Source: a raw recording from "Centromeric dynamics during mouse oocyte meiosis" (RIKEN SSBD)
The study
The collection holds confocal time-lapses on SUMO, PIAS ligases, Sgo2 and PP2A at centromeres, and on centromeric cohesion, in mouse oocytes.

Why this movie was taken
It is one of several recordings of oocytes expressing mNeonGreen-PIAS1(dn)-CENP-C, in which the dominant-negative C350S form of the SUMO ligase PIAS1 is fused to the centromere protein CENP-C. The collection also has oocytes expressing mNeonGreen-CENP-C without PIAS1(dn), probably the comparison. Left panel: fluorescence, a maximum projection of 10 planes 2.7 µm apart; green is the fusion, magenta is H2B-mCherry (chromosomes). Right panel: transmitted light, middle plane only. Each panel is a field of 30 µm, so it need not show the whole oocyte. There are 59 frames about 15 min apart, from 0 to 872.7 min; the meiotic stage at time 0 is not recorded. Projection can overlay objects at different depths. Whole-field jumps are probably the microscope re-centring on the chromosomes. Images are smoothed, gamma 0.8, with fixed contrast per channel, so a weak channel can show mostly background; bleaching is uncorrected. This recording was not chosen for what it shows and may be uneventful.

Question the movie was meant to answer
Not stated; probably, how do the chromosomes and the green fusion signal behave over time in an oocyte expressing PIAS1(dn) fused to CENP-C?

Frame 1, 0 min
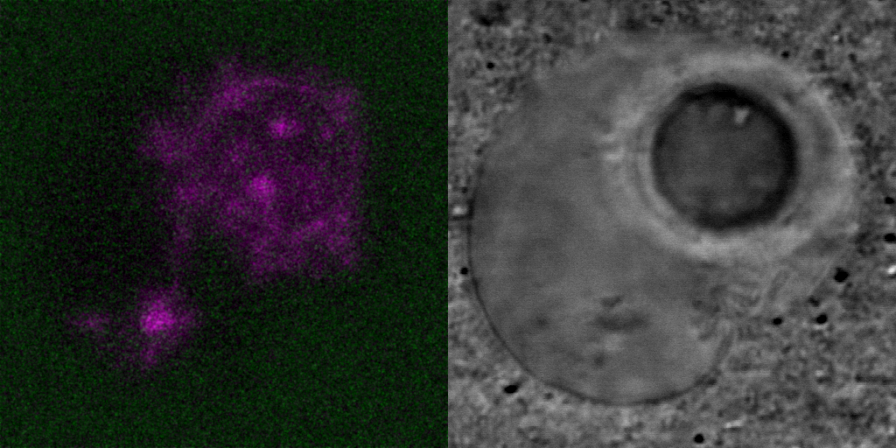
This is a fully formed oocyte nucleus, the germinal vesicle, still in the long prophase I arrest. Its envelope remains visible as a smooth boundary along much of its edge, and one large, dense nucleolus sits inside. H2B-mCherry marks chromatin spread as a loose, patchy mass around the nucleolus, with a few brighter spots that are probably clustered pericentromeric heterochromatin. Another compact clump lies well away from it, so the bivalents have not yet condensed into separate bodies. The envelope is indented and wrinkled on one side, which could be an early sign of breakdown or just a fold.

In oocytes generally, Cdk1–cyclin B activation dissolves the envelope and nucleolus, chromosomes condense, and a spindle gradually aligns the bivalents. Separase then cleaves arm cohesin so homologues part and a polar body forms, while Sgo2–PP2A protects centromeric cohesin to hold sister chromatids together until meiosis II.

CENP-C, part of the inner kinetochore, here carries catalytically dead PIAS1 to centromeres, probably to disturb local SUMO modification. The experiment can show whether chromosomes still condense, align and segregate. No centromeric foci of the fusion stand out yet. The cytoplasm already gives a diffuse signal, about a third lower inside the nucleus, so the fusion is probably made but kept out by the envelope rather than simply scarce. In companion oocytes, CENP-C without PIAS1(dn) already marks centromere clusters at this stage, so the PIAS1(dn) part or the fusion's size probably hinders nuclear entry.

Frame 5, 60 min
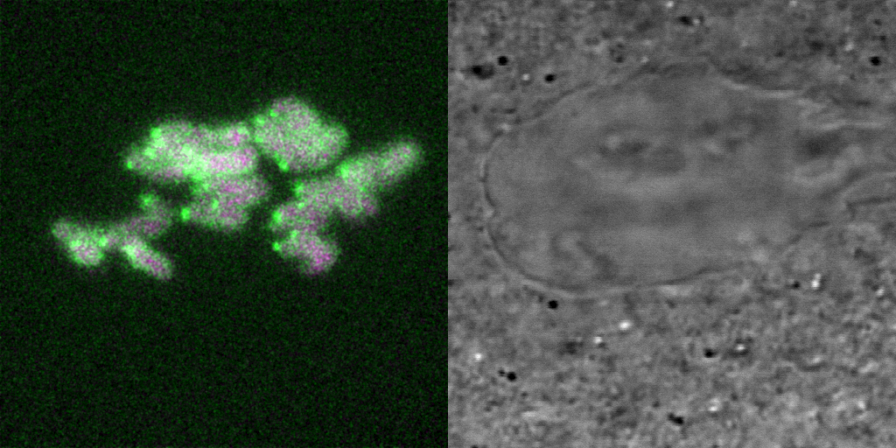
The oocyte has resumed meiosis I. The nucleolus was still intact at 15 min but had disassembled by 30 min, and H2B-mCherry chromatin was drawing into thicker masses. By 60 min these are compact, partly separate bodies, consistent with condensing bivalents, some still clumped. Cdk1 activation probably drives both changes. A wrinkled boundary still surrounds the organelle-poor area, so collapsed envelope outlasts the loss of its barrier.

That barrier failed between 15 and 30 min: the PIAS1(dn)–CENP-C signal, lower in the nucleus than in the cytoplasm until 15 min, had evened out by 30 min, when the first faint foci appeared on chromatin. The fusion then loaded strongly by 45 min. Cytoplasmic protein admitted through the permeable envelope explains this timing. Bright foci, many at the ends or edges of chromosomes, fit mouse centromeres, which lie near chromosome ends. The fusion also coats whole chromosomes, so its effects may not be confined to centromeres. Oocytes expressing CENP-C without PIAS1(dn) show the same coat at this stage, so CENP-C or simple excess is enough to cause it. No aligned plate has formed.

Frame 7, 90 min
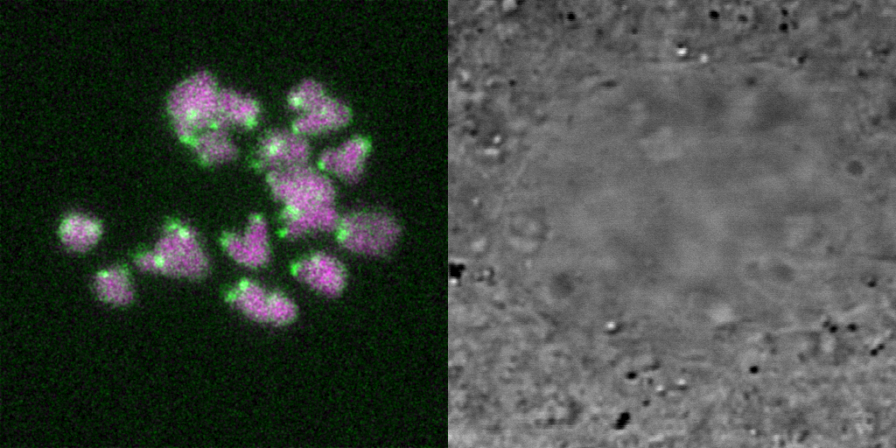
The oocyte has moved into early prometaphase I: its chromosomes have separated into individual condensed bodies. The large clumps seen at 60 min were opening by 75 min, and by 90 min most bodies stand apart, though overlap leaves fewer than the 20 expected bivalents countable. Condensin and topoisomerase II probably drive this resolution. The wrinkled boundary, still partly visible at 75 min, has largely faded by 90 min, so envelope remnants have probably dispersed, leaving an organelle-poor zone.

PIAS1(dn)–CENP-C has begun to leave the chromosome arms, which have lost about a third of their signal since 60 min, while centromeric foci stay bright. Its action may therefore become more local than the earlier coating suggested. The cytoplasmic signal falls slightly too, so nothing shows the protein accumulating there; loss of weak arm binding, perhaps through phosphorylation, protein turnover and bleaching may all contribute. CENP-C without PIAS1(dn) clears from arms over the same period in a companion oocyte, so this is not peculiar to the PIAS1(dn) fusion.

Several bodies, including a V-shaped one with a focus at each tip, point their centromeres toward a central chromosome-poor space. This fits bivalents gathering around an early microtubule mass with arms outward, but microtubules are unlabelled. No plate has formed.

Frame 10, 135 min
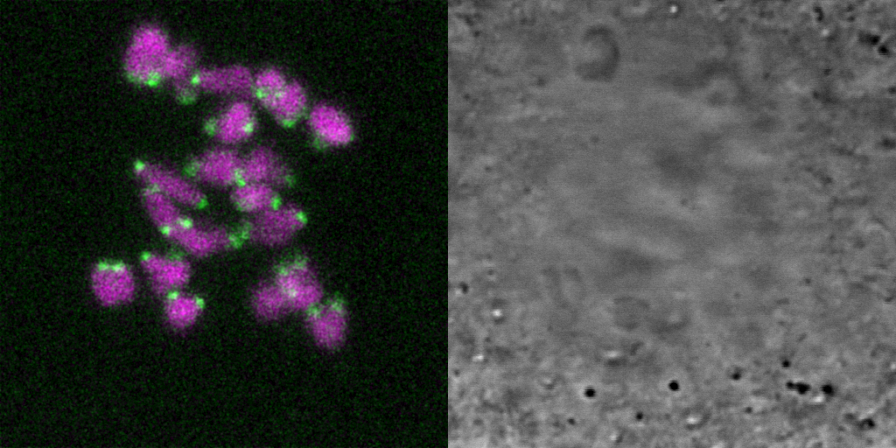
The bivalents are being actively rearranged in prometaphase I, and some now look pulled from both ends. Several central bodies have become rod-like by 135 min, a few with a PIAS1(dn)–CENP-C focus at each end. That is what a bivalent looks like when its homologous centromeres are drawn in opposite directions, although overlapping neighbours could mimic it. The rods do not share one axis, so a settled bipolar arrangement is unlikely. In mouse oocytes, early kinetochore attachments are commonly unstable and corrected over hours.

Outlying bivalents still mostly direct their centromeres inward at 105 and 120 min, supporting the central microtubule mass proposed earlier. By 135 min the group is longer and narrower and chromosomes occupy its middle, perhaps because they ride on the surface of that mass or because the whole assembly has turned.

The fusion has faded further from the arms, leaving discrete centromeric foci. PIAS1(dn) at centromeres has not prevented condensation or chromosome movement so far; no plate has formed.

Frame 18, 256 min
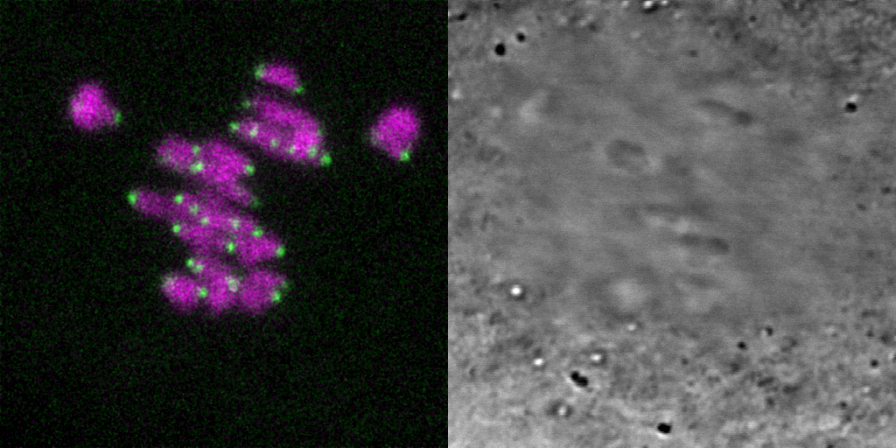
The oocyte has built a bipolar spindle and is bi-orienting its bivalents. At 150 min the rods still lay at mixed angles, but by 181 min many were stretched nearly parallel, with PIAS1(dn)–CENP-C foci at opposite ends, stacked in a column across that axis. This is the geometry expected when homologous kinetochores are pulled toward opposite poles while chiasmata, held by arm cohesin, resist. Faint striations along the same axis in the organelle-poor zone suggest the otherwise unlabelled spindle.

Congression is slower and incomplete. Several bivalents lay away from the column at 181–211 min; by 256 min two clear outliers remain, one on each side. Their compact, rounded shape suggests little tension, so they are probably not yet bi-oriented. The column is still staggered and kinked, so this is late prometaphase rather than a settled metaphase plate.

Centromeric PIAS1(dn) therefore has not blocked bipolar stretching of most bivalents. Lagging outliers alone do not show a defect, since normal mouse oocytes also align over hours.

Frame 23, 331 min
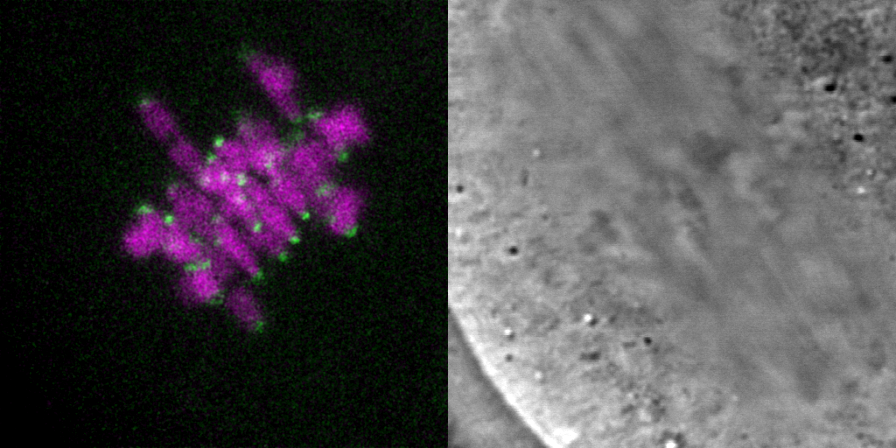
The oocyte has gathered its last outlying bivalents, but congression has not produced a settled plate. Both outliers had reached the group by 271 min, probably carried by motors and then by bipolar attachment. Most bivalents are now parallel rods with PIAS1(dn)–CENP-C foci toward opposite ends, so bi-orientation persists.

Some bodies are unusually long and thin or sit off the equator. At 286 min one slender body reached far toward one pole, while a small body stood about 1 µm clear of the group on the other side, its single focus at the tip facing away. It was not distinct at 301 or 316 min, and at 331 min a similar small body again juts out toward what appears to be the same pole, with slender bodies projecting the other way. They may be strongly stretched bivalents or bivalents oscillating under unequal pull, and the small body's disappearance at 301–316 min fits that. A homologue separated early, by weakened arm cohesion, is possible but unproven, because partners may be hidden in the projection. Two separating sets have not formed, so this is not anaphase.

The rods and the fibrous striations have turned together, so the spindle, or the whole oocyte, has rotated. The cortex has also come into view while the chromosomes stay roughly centred, suggesting that the spindle is shifting toward it, lying nearly parallel to that surface.

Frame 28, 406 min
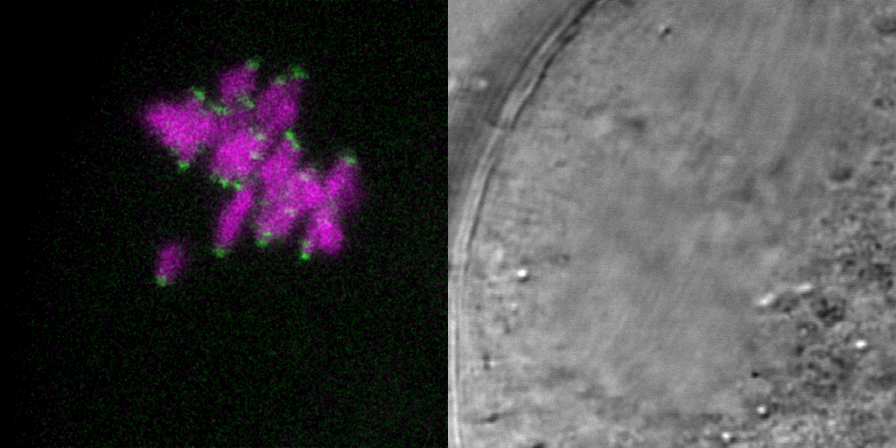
The oocyte is still holding most bivalents under bipolar tension in metaphase I, but one small chromosome body has lost, or never kept, a place in the plate. At every timepoint since 331 min a body like this lies on the same poleward side, usually less than 1 µm from the group. By 406 min it stands about 2 µm clear, with its PIAS1(dn)–CENP-C focus at the tip facing away from the plate. It carries only about a third of the H2B-mCherry signal of a typical isolated bivalent earlier in this oocyte. That strengthens the earlier possibility of a small homologue separated early and pulled to one pole, though a single chromatid would also fit; whether its sisters are still together cannot be read. A small bivalent whose second centromere is dim or out of the projected planes is not excluded. Weakened arm cohesion or a missing chiasma could explain it, and a link to PIAS1(dn) is unproven.

On the opposite side, a larger body that stood nearly apart at 346 min had rejoined by 361 min, and slender bodies still projected at 376–391 min, so bivalents were oscillating rather than escaping. The plate was kinked again at 406 min, with no anaphase. Spindle axis and nearby cortex turned together and remain roughly parallel, so the oocyte probably rolled. The plate's end is now somewhat closer to the cortex.

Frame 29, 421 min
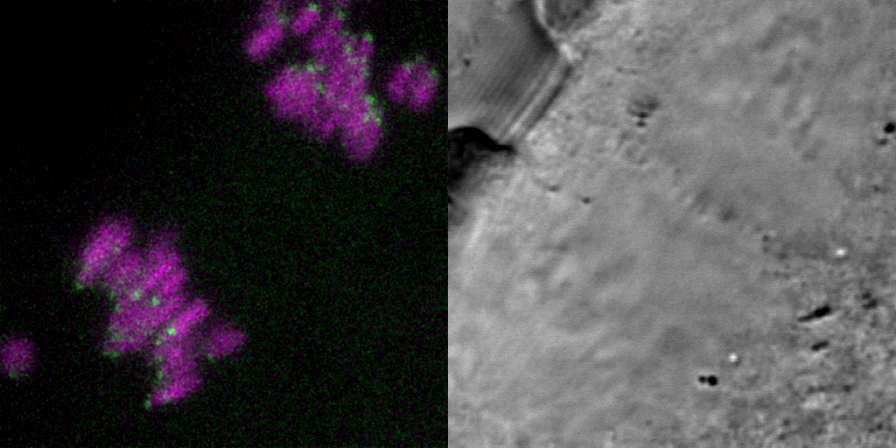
The oocyte has entered anaphase I. Within one 15-minute interval the single, kinked plate has become two chromosome sets almost 20 µm apart, with no chromosome bridge visible between them. APC/C activation has probably destroyed securin and cyclin B, freeing separase to cleave arm cohesin, so homologues part and spindle elongation widens the gap. Many PIAS1(dn)–CENP-C foci lie on the poleward side of each set, as expected if kinetochores lead. Centromeric PIAS1(dn) has therefore not blocked homologue separation. Counts, and whether every sister pair stayed joined, cannot be read here.

One body lies poleward of the set nearest the earlier outlier and is probably the same chromosome. Running about 10 µm ahead of its set, it was probably already free of its partner before anaphase, whether as a homologue or a lone chromatid. A two-lobed body also stands apart beside the other set.

The row of granules midway between the sets probably marks the spindle midzone. The neighbouring cortex is indented near that plane, possibly an early furrow. The spindle remains roughly parallel to this cortex, so polar body size is uncertain.

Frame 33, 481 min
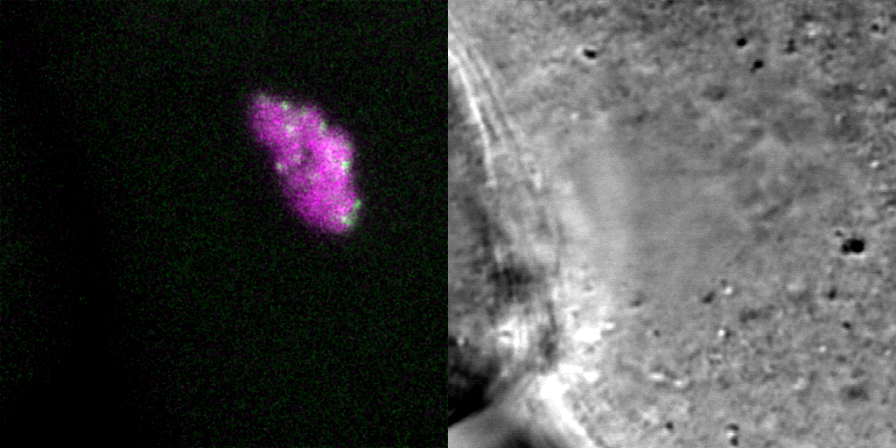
The oocyte is completing meiosis I: the cleavage furrow has cut between the two chromosome sets, and the set still in view has gathered into one mass. The indentation seen near the midzone at 421 min was an early furrow. By 436 min it had deepened around a domed lobe, and by 451 min a membrane boundary crossed the spindle plane with fibrous material beside it, probably midzone microtubules. RhoA-driven actomyosin probably powered this fast ingression. Final abscission cannot be judged.

The sets kept separating, to more than 25 µm by 451 min. The lobe looks broad, fitting division of a spindle parallel to the cortex, but neither daughter is fully shown, so polar body size and which daughter is tracked stay uncertain.

In the tracked set, the two-lobed body no longer stands apart, so it probably rejoined. Many PIAS1(dn)–CENP-C foci still face away from the division plane. Chromosomes are too packed to judge sister cohesion. The other set, with the earlier outlier, has left view.

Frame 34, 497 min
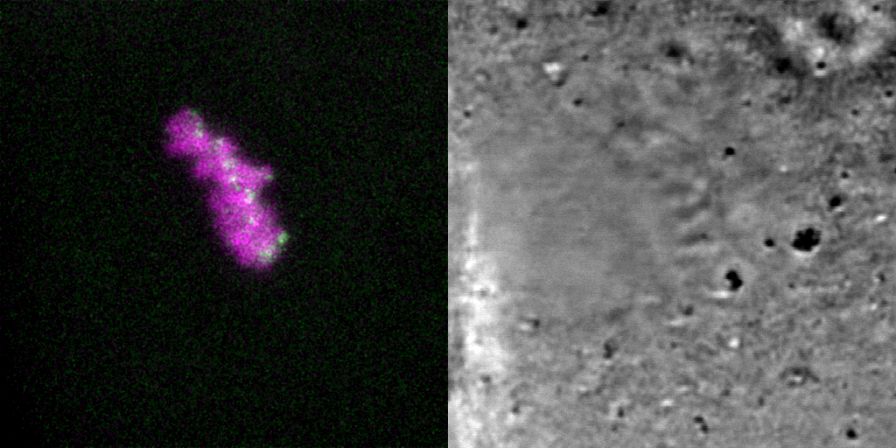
The chromosome set kept by this daughter is staying condensed and packed together, as expected for an oocyte passing straight from meiosis I toward meiosis II without an interphase. The broad mass of 481 min has become a slightly longer, narrower, lobed band by 497 min, still covering about 50 µm², so the set has changed shape without opening out. A rounded group sits at one end and a small body projects from the side away from the division plane. No nuclear boundary has formed in the surrounding organelle-poor zone. In mouse oocytes, cyclin B–Cdk1 activity soon rises again and keeps chromatin condensed while a new spindle assembles, which probably explains this rearrangement. Turning of a flat set toward edge-on could produce some of the narrowing.

PIAS1(dn)–CENP-C foci now run in a row along much of the band, with a few at its outer edge, so centromeres are still grouped. The projecting body carries a faint focus at its tip and could be a chromosome beginning to separate from the mass. Sister cohesion remains unreadable, and this band is not yet evidence of a metaphase II plate.

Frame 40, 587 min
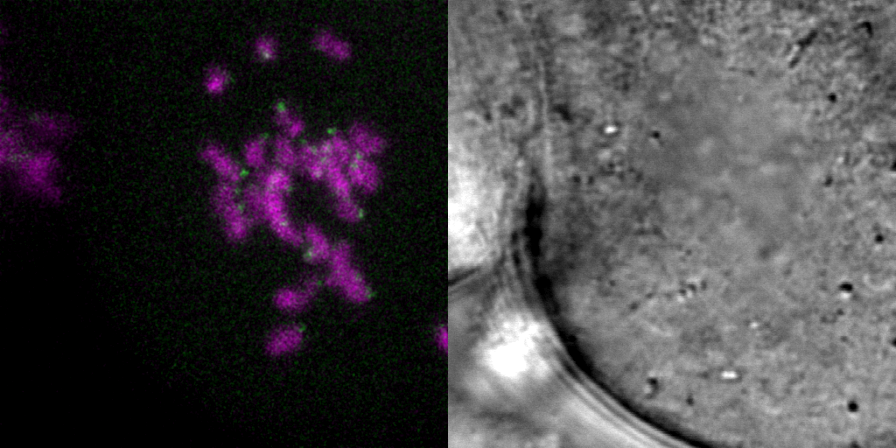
The chromosomes kept in this daughter have dispersed instead of settling into a metaphase II plate. The mass loosened by 512 min, and by 527 min groups spanned about 25 µm. They then resolved into small condensed bodies, and no nuclear envelope formed. Faint striations through the organelle-poor zone at 542–557 min suggest microtubules, probably a new spindle along which the bodies move. By 587 min many have regathered loosely, but several remain scattered toward both ends and one lies at the field's edge.

Many bodies at 557–572 min are small ovals, often with one PIAS1(dn)–CENP-C focus near a tip. They seem to outnumber the 20 sister pairs expected, which suggests that some sister chromatids have separated early. Weakened centromeric protection of cohesin by Sgo2–PP2A could explain this, with PIAS1(dn) a possible cause. Splayed arms, overlap and unequal segregation prevent a firm count, and normal prometaphase II also scatters chromosomes transiently.

The other chromatin set has reappeared across the cell boundary, probably in the sister daughter, confirming cytoplasmic division.

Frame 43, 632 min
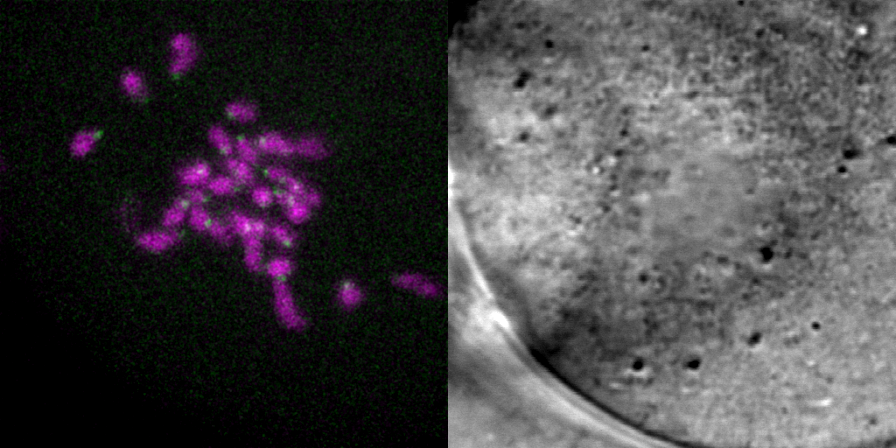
The daughter cell has kept its chromosomes condensed and in motion but still has not built a metaphase II plate, about 3.5 hours after anaphase I. The central group drew closer together by 617 min, when faint parallel striations in the organelle-poor zone suggested a spindle, and it is still loosely together at 632 min. Bodies lie well outside it on both sides at both times, so the spindle gathers most chromosomes without capturing all. In a companion oocyte expressing CENP-C without PIAS1(dn), chromosomes also scattered at first but regathered into one compact group within about 2.5 hours of anaphase.

Most bodies are now short, separate ovals, many with a single PIAS1(dn)–CENP-C focus near one tip. They again appear to outnumber 20, strengthening the case that some sister chromatids separated early. A lone chromatid has no sister kinetochore to oppose its pull, so it cannot bi-orient normally, which would explain the persistent scatter. Several outliers point their focus back toward the group, fitting attachment to one side of the spindle with arms trailing outward.

Failed Sgo2–PP2A protection is a likely route. The contrast with the companion oocyte favours an effect of PIAS1(dn), but one such cell cannot prove it. Overlap, unequal segregation and slow alignment remain alternatives.

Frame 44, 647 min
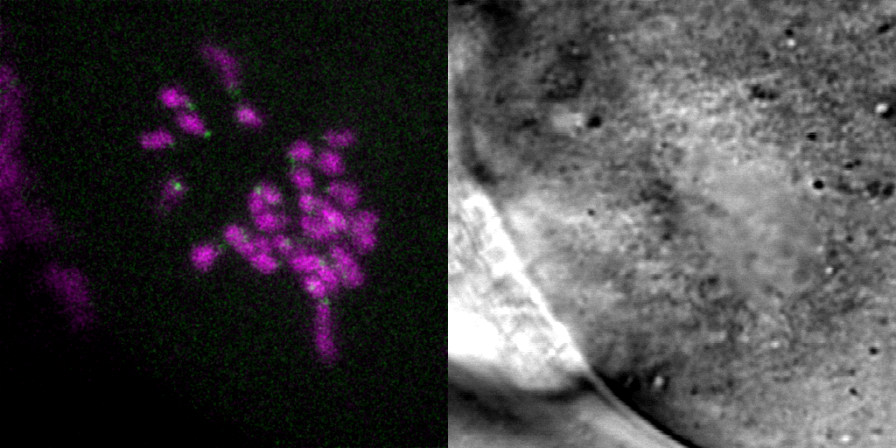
The meiosis II spindle still holds most bodies in a loose cluster without forming a plate or retaining them all. The cluster, within the organelle-poor zone, is no tighter at 647 min than at 632 min, and the bodies standing apart on the side facing the neighbouring cell have grown from three to about six. The nearer of two outliers on the opposite side has probably rejoined; the farther one may simply be outside the recentred field.

The looser packing now shows about 25–30 small condensed ovals, again more than 20, which strengthens the case for early sister separation, although an unequal first division could also add bodies. Several outliers, and the elongated body trailing from the cluster, carry a PIAS1(dn)–CENP-C focus at the end facing the group. Their centromeres are probably being drawn inward by microtubules or motors while the arms lag, as unpaired chromatids could do without achieving stable bi-orientation.

Across the clear membrane boundary, the sister daughter's chromatin looks dim and smeared, perhaps decondensing or merely out of the imaged depth.

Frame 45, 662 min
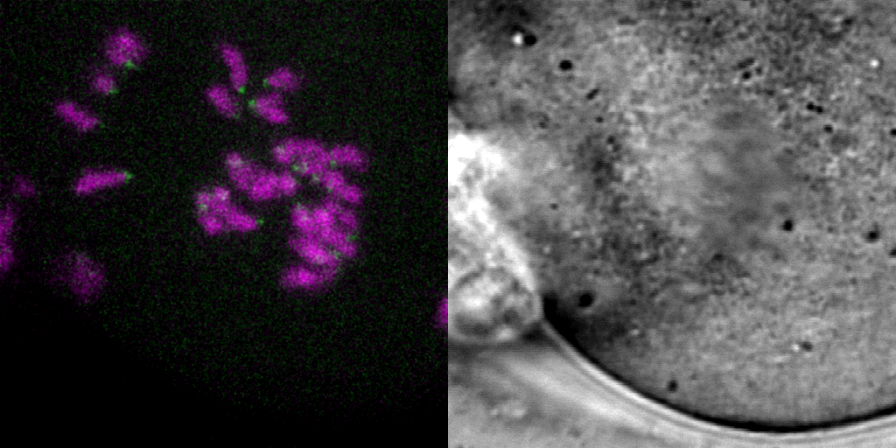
The meiosis II chromosomes still lack a plate, and the loose cluster of 647 min has broken into lobes; bodies seem to be exchanging between it and its surroundings. By 662 min four bodies sit just outside it, and four more lie farther toward the neighbouring cell. A body at the opposite edge of the field may be the far outlier that had dropped out of view.

The nearer four bodies turn their PIAS1(dn)–CENP-C foci toward a shared centre, with arms splayed outward. A local microtubule focus could collect centromeres this way, but they could also be sister pairs still joined or close at their centromeres, so not every small body is necessarily a freed chromatid. The farther outliers still mostly point their centromeres toward the cluster, supporting one-sided attachment.

The sister daughter ends in a rounded membrane at the boundary. Its chromatin remains dim and blurred, so decondensation is still unproven.

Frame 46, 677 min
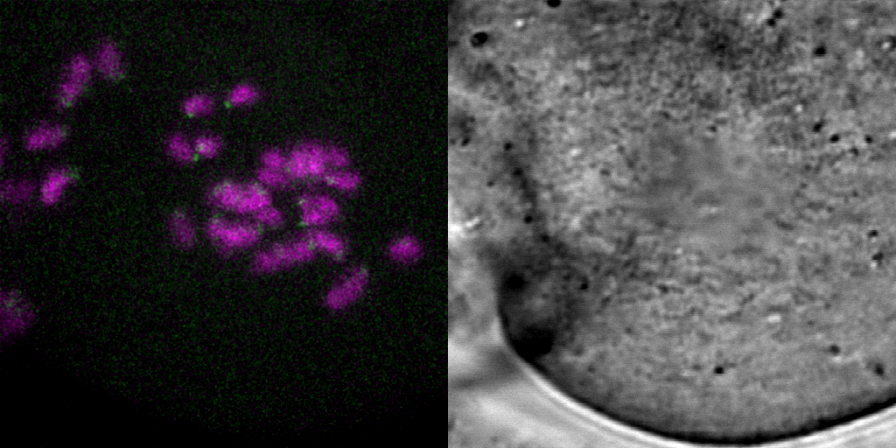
The meiosis II spindle is still rearranging chromosomes without holding them, and the cluster has opened further into small rows and short bodies. Of the four bodies that met at a shared centre at 662 min, two appear to remain paired around a PIAS1(dn)–CENP-C focus, while two stand apart, each with its own focus near one end. The local gathering was therefore probably temporary. The remaining pair could be sisters still joined at their centromeres, and the lone bodies fit freed chromatids, but identities cannot be followed securely across 15 minutes.

Two isolated bodies now lie on the side away from the neighbouring cell; one may be the far outlier, brought closer. Several outliers on the neighbour's side keep their focus toward the cluster, still fitting one-sided pull.

The boundary with the sister daughter has become indistinct, with a dark, granular line nearby. The cell has probably rolled or shifted in focus, so failed cytoplasmic division is not implied, but some neighbour-side bodies can no longer be assigned confidently to this daughter.

